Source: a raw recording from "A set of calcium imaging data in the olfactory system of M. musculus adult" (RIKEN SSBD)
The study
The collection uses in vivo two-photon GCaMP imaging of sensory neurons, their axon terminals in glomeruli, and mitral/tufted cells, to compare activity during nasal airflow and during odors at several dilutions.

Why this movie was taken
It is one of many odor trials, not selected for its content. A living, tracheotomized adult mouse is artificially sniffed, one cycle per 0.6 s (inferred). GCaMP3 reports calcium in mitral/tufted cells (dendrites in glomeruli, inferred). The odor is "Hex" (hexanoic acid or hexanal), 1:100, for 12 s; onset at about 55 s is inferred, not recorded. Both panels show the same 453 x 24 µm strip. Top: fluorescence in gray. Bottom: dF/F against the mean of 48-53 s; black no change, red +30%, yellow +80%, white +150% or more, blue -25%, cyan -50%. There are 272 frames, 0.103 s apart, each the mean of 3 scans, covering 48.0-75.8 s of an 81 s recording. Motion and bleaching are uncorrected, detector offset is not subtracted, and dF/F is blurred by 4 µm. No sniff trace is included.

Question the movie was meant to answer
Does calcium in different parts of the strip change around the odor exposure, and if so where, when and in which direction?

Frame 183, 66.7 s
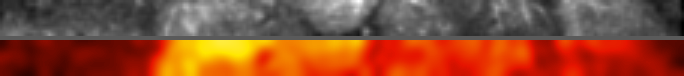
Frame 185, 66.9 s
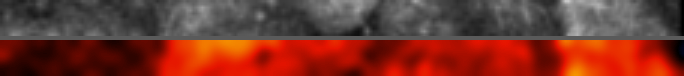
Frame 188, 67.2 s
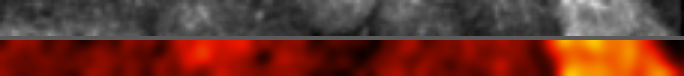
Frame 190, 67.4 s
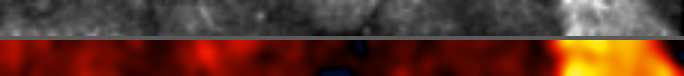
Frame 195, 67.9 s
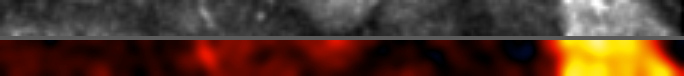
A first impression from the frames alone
One inhalation is skipped at offset, then pulses return on beat and grow. Seen in frames and measured in the notes: tufts peak at 66.6 s, stay near baseline through 67.5 s, then peak at about 25% (67.7 s), 37% (68.4 s), 45% (69.0 s) and about 50% (69.5-70.8 s), in step with the 0.6 s rhythm. The skipped beat lies well below the 15-20% troughs of later cycles. Inference: simple washout should leave the first post-odor inhalation with the most residual odor, so it should not be the weakest. A brief suppression at offset, recovery of adapted sensory neurons, or odor re-released from mucosa or tubing could explain it. The recovery coincides with the decay of the large glomerulus from about 90% to 20%, so slow inhibition between them remains possible.

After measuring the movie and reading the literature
Smell relay misses one sniff, then resumes
When a strong odor ended, one cluster of smell-relay dendrites in a mouse's olfactory bulb gave little or no answer to the very next sniff, then pulsed with each later sniff for at least seven seconds, in all four repeats from one field of view; the cause was not tested.

The tests that would settle the cause cannot be run here: there is no airflow, valve or odor record, no imaging of sensory axons, and one odor at one strength and duration. What follows is one glomerulus in four repeats.

In this mouse the nose is ventilated at one sniff per 0.6 s, and mitral/tufted dendrites report calcium sniff by sniff. Before the odor, the tapered glomerulus already gives a small pulse with each sniff of clean air. The odor enlarges it.

Seen: after the last odor-driven pulse (66.57 s in this movie) the signal falls smoothly to 8% with no rise at the next beat; pulses return at 67.70 s and reach nearly 100% by 69.5 s. The skip occurs in 4 of 4 trials, including one whose offset is 0.3-0.4 s later. Growth is clear in only 2 of 4.

The skip is more than the odor leaving. The missed beat carries between none and about a quarter of a normal clean-air pulse, below the weakest pre-odor beat in 4 of 4 trials at three assumed indicator decays. A normal pulse inserted into the same gap is recovered, so decay did not hide it. A cruder swing measure fails at the slowest decay in two trials, and trial 2 retains the most. Image shifts, clipping and frame averaging do not explain it.

The nose probably did sniff: the right-hand glomerulus pulses in that cycle in 4 of 4. But its modulation there is smaller than before, though above its clean-air level, so a weaker sniff remains possible.

The first reader expected the first post-odor sniff to be strongest. Another odor-driven glomerulus argues otherwise: its pulse collapses on the same beat in 4 of 4. What needs explaining is the lost clean-air response and the larger pulses afterwards. Those sit near the pre-odor airflow phase, which fits an enhanced airflow response or weak residual odor.

Inferred: a brief refractory state after strong stimulation, then rebound or afterimage (about 45%). Inhibition from the right glomerulus is possible (25%), although it is most active one cycle later, when the tapered one has resumed. Purging then residual odor is 20%; a disturbed sniff 8%.

The source paper was unavailable (searches 7, 20). The nearest result opened is PMC6397952: mitral/tufted cells fire less on the single sniff after a concentration drop and recover partly on the next. What is left as new is a response reduced below clean air for one sniff and then enlarged for seconds. With one glomerulus counted, it is a new case of a known kind. Varying sniff rate would show whether the gap is one sniff or about 0.6 s.

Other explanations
1. Circuit inhibition from the right glomerulus or surround, about 25%. For: its offset surge begins in the skipped cycle. Against: its mean activity is highest in the second cycle (1.70-1.84, against 1.14-1.32 in the first), when the tapered glomerulus already pulses again, 4 of 4; beat-by-beat r -0.29, 0.03, -0.36, -0.43. The negative r in 3 of 4 leans toward inhibition but both signals simply drift with time. A brief onset-triggered inhibition is not excluded.

2. Odor delivery: clean purge, then residual odor returning from tubing or mucosa to a sensitive glomerulus, about 20%. For: long slow tail; later phase; PMC6597857 notes incomplete clearance. LeftG in trials 2 and 4 shows slightly more modulation one or two beats later than at the missed beat (0.5 to 0.9; 0.6 to 1.3-1.5). Against: a purge does not explain loss of the clean-air pulse; leftG in trials 1 and 3 and mid, mid2 in all trials show no re-emergence.

3. Weak or disturbed sniff, about 8% (raised after). For: the right glomerulus's modulation is reduced in that cycle. Against: it still pulses in 4 of 4, and mid, mid2 and far left are modulated above their clean-air medians in most trials; the rhythm resumes in register. An entirely missing sniff is unlikely.

4. Imaging, averaging or display artefact, about 2%. Frames average 3 scans (0.103 s, about 6 per sniff), the same for seen and missing pulses; excerpting and static ROI averaging cannot delete one beat; no clipping in the gap. Indicator decay explains the smooth fall, but an inserted pulse survives it.

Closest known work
Nearest, PMC6397952 (opened), Odor Concentration Change Coding: mouse mitral/tufted spikes on the single sniff after a concentration step. Same: nearly all change-sensitive responses fire less on the sniff after a downward step, with incomplete recovery on the following one. Differs: steps between two odor concentrations, single units. Left as new: after full removal of a 12 s odor, one glomerulus's response falls below its own clean-air response for one sniff and then exceeds it for seconds.

PMC3578271 (opened): juxtaglomerular OFF cells firing at offset. Same: offset-locked response. Differs: other cells, no sniff-by-sniff skip.

PMC6597857 (opened): artificial inhalation; small post-odor transients attributed to incomplete clearance; clean air excites or suppresses some cells. Differs: 0.25 Hz, no skipped beat reported in passages read.

PMC8059884 (opened): glutamate on mitral/tufted dendrites, some responses returning slowly after offset.

PMC11521970 (opened): odor-evoked K current, a possible mechanism only.

PMC7378796 (opened): sniff-locked OSN and M/T activity.

PMC5719977, PMC4585128, PMC11908152, PMC6325062, PMC10904487, PMC13116878: opened by keyword only, nothing matching. Patterson, Lagier and Carleton 2013 (PMC3761593, odor afterimage) is a lead from its title; not in the open collection.

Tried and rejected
- Missing sniff: unlikely, since the right glomerulus pulses in that cycle in 4 of 4. A weaker sniff is not excluded: its modulation is reduced there.
- Indicator decay hiding a normal pulse: rejected by the insertion test, 4 of 4.
- Clipping in the gap, motion, repeated frames: rejected.
- One tuft only: rejected; five sub-ROIs share the gap.
- Slow inhibition following the right glomerulus's decay: weak, as its activity peaks after the tapered glomerulus has resumed.
- Steady growth as a general rule: rejected; 2 of 4 clear.
- Swing test as tau-independent: fails at 0.36 s in trials 2 and 4; the template test holds at all three tau values.

